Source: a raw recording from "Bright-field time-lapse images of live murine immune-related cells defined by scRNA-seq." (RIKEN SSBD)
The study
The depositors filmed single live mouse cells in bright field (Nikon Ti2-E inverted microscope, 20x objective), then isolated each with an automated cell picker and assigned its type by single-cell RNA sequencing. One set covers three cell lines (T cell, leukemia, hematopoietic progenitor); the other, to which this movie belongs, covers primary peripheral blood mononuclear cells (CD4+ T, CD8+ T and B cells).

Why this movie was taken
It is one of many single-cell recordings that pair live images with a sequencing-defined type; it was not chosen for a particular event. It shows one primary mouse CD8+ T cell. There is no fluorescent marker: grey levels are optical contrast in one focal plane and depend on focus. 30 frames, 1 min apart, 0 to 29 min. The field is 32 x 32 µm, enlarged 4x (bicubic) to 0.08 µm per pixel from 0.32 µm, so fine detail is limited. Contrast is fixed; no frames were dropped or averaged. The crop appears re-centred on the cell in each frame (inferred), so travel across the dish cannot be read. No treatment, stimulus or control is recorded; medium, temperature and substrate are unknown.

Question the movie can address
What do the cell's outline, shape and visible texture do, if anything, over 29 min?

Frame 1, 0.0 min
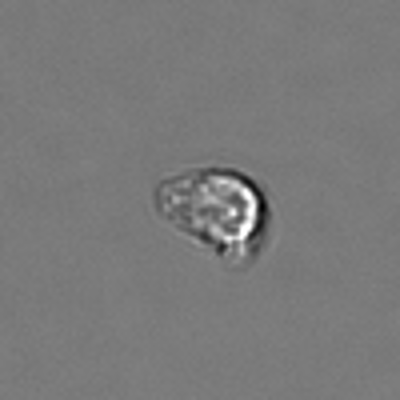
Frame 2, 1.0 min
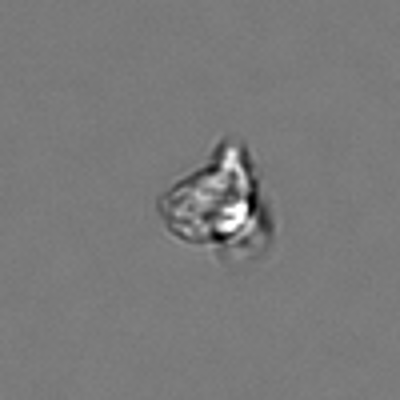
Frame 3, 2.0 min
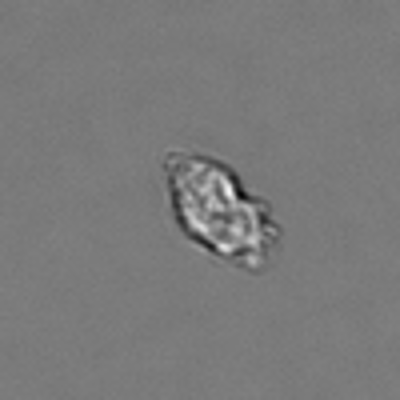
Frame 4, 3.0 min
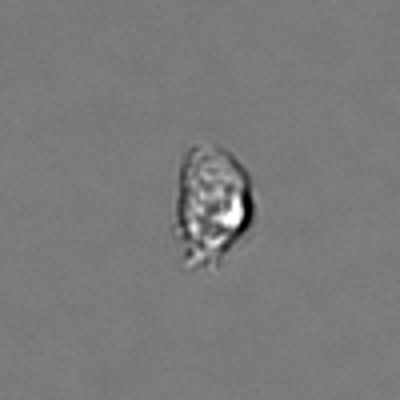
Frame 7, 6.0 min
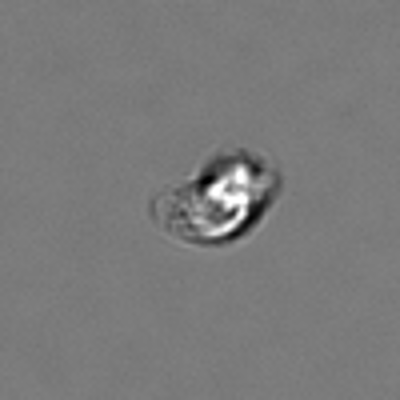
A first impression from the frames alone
The cell returns to nearly the same bearing after each detour. In the frames, the ragged front faces a similar way at about 3-4, 7-8, 10-12, 17-19, 24-25 and 28-29 min. Between these runs the cell swings far off axis (5-6, 13-15, 20-22, 26 min) and then comes back. The notes give about 150 um net over a 190 um path, which is straight for a cell with so many sharp turns. The exit at 23 min, read as a repolarisation, also brings the cell back toward its earlier general course. Crawling T cells can keep polarity, but an internal axis would have to survive the near-rounding at 22 min. Inference: a persistent outside bias (gradient, slope, gentle flow) or a directional memory restores the course. The notes say other cells in the dataset moved the same general way before this, which favours an outside bias.

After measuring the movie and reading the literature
A crawling T cell tends to regain its course
One mouse CD8 T cell turned sharply many times yet ended about 149 µm away on a loosely kept heading, and three of five other cells examined had net headings within 12 degrees of it, which hints at an outside bias that these cropped movies cannot identify.

The path is solid, the return is suggestive, and the cause is untested. A CD8+ T cell filmed for 29 minutes turned sharply and often, but it went somewhere. The crop follows the cell, so its position in the frame says nothing; the mottled background shifts behind it and registers in 29 of 29 steps. The cell covered 190 µm and ended about 149 µm away, mostly down the image. Frames were not averaged or dropped, and the result is similar from background motion alone (straightness 0.79 either way), so cropping did not create the path. At one frame a minute, shorter turns are missed. Only 30 minutes of one cell are available.

Does it come back after detours? In 4 of 6 detours it returned within 35° of its old heading. That beats tracks with single turns shuffled (p=0.014) but not clearly tracks with turns shuffled in blocks (p=0.053; with background motion alone, 0.17). Headings minutes apart stay correlated at about 0.6 without decay, and a restoring-turn model is marginal (p=0.037). The bearing wanders from 49° to 101° between thirds. 'Tends to regain a loose course' fits; 'nearly the same bearing' does not.

Is it crawling or carried? Its long axis follows its displacement, less so when mean drift is removed. Simulated crawlers show that this test works; up to about 45% of the net motion could still be passive. For the plate 6 and plate 8 cells half or more could be passive.

Is the compass outside? Three of five other movies share the net heading within 12°: T cells of plates 6 and 8, and a nearly round plate 5 cell that glided about six minutes before stopping. Two of these share a background pattern and may not be independent; counted as one, chance is 0.013, with a window chosen afterwards. The two plate 2 cells disagree: a T cell went at -12° and a B cell stayed put. This favours an outside bias, as the first reader inferred, at about 60%. Flow, tilt and a gradient are untested; no free particles showed flow in the main movie.

No paper comes with the record. The nearest opened result, a biased random walk of human T cells in a CCL19 gradient (PMC8033042), already covers this kind of motion. Nothing new in kind is shown. The useful warning is that motility in these movies may carry a common direction; uncropped fields with beads or dead cells would settle it.

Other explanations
1. Ordinary persistent random walk with a lucky straight track: about 20%. For: block-shuffled nulls give p=0.053-0.17 for return and 0.06-0.07 for straightness; bearing wanders 49-101°. Against: p=0.01-0.04 on simpler nulls; shared bearing.

2. Internal directional memory: about 10%. For: correlation outlasts detours of 1-3 min; zig-zag memory of 30-40 s in Dictyostelium (PMC3310873) and after-flow memory in CD4+ T cells (PMC10651737). Against: does not explain a shared bearing; turns do not clearly alternate (p=0.24).

3. Passive transport or stage drift alone: about 10%. For: shared bearing, round glider, flat alignment profiles in two other cells. Against: in the main cell full drift lies outside the bootstrap range, and simulated crawlers recovered true drift of 0, 0.5 and 1.0 distinctly; plate5_71 sat nearly still after 8 min, so no steady stage drift in that recording; residual steps are uncorrelated between movies in 15 of 15 pairs.

4. Chemical gradient versus flow-oriented crawling (both within the best explanation): cannot be separated here.

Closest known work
Nearest: PMC8033042 (passages opened): human T cells in a CCL19 gradient show a biased random walk. Same: irregular T-cell tracks with directional bias. Differs: known gradient, human cells under agarose, population statistics. What is left as new is only one mouse CD8+ cell showing a similar pattern under an unrecorded cue.
PMC10651737 (passages opened): review of flow-guided T-cell crawling, with memory for at least 30 min after flow stops on mixed ICAM-1/VCAM-1. Differs: imposed flow and defined coatings; here both unknown.
PMC3310873 (passages opened): Dictyostelium zig-zag turning from a short cortical memory. Differs: organism; memory of about half a minute.
PMC7237209 (not opened, abstract opening in search): T cells in zebrafish, mainly undirected random walks. Differs: in vivo, no fixed bearing described there.

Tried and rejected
Matching the main movie's background to other movies, to place cells in one field: no secure match (peaks 15-20 against 15-16). Background brightness flicker as a test of simultaneous recording: difference correlations -0.33 to 0.32, uninformative. Drifting particles as flow tracers: none in the main movie, few hits in two others, no usable trace. Automatic blunt-end polarity: weak sign only (mean cosine 0.35; 0.58, -0.05 and 0.42 in plate8_47, plate6_56 and plate2_14), so front identity rests on the overlay by eye. plate8_47 steps after 27 min failed registration and were left out of step statistics and its 69° heading. A check's plate6_56 background-only return value has no detours in the data and is not used.

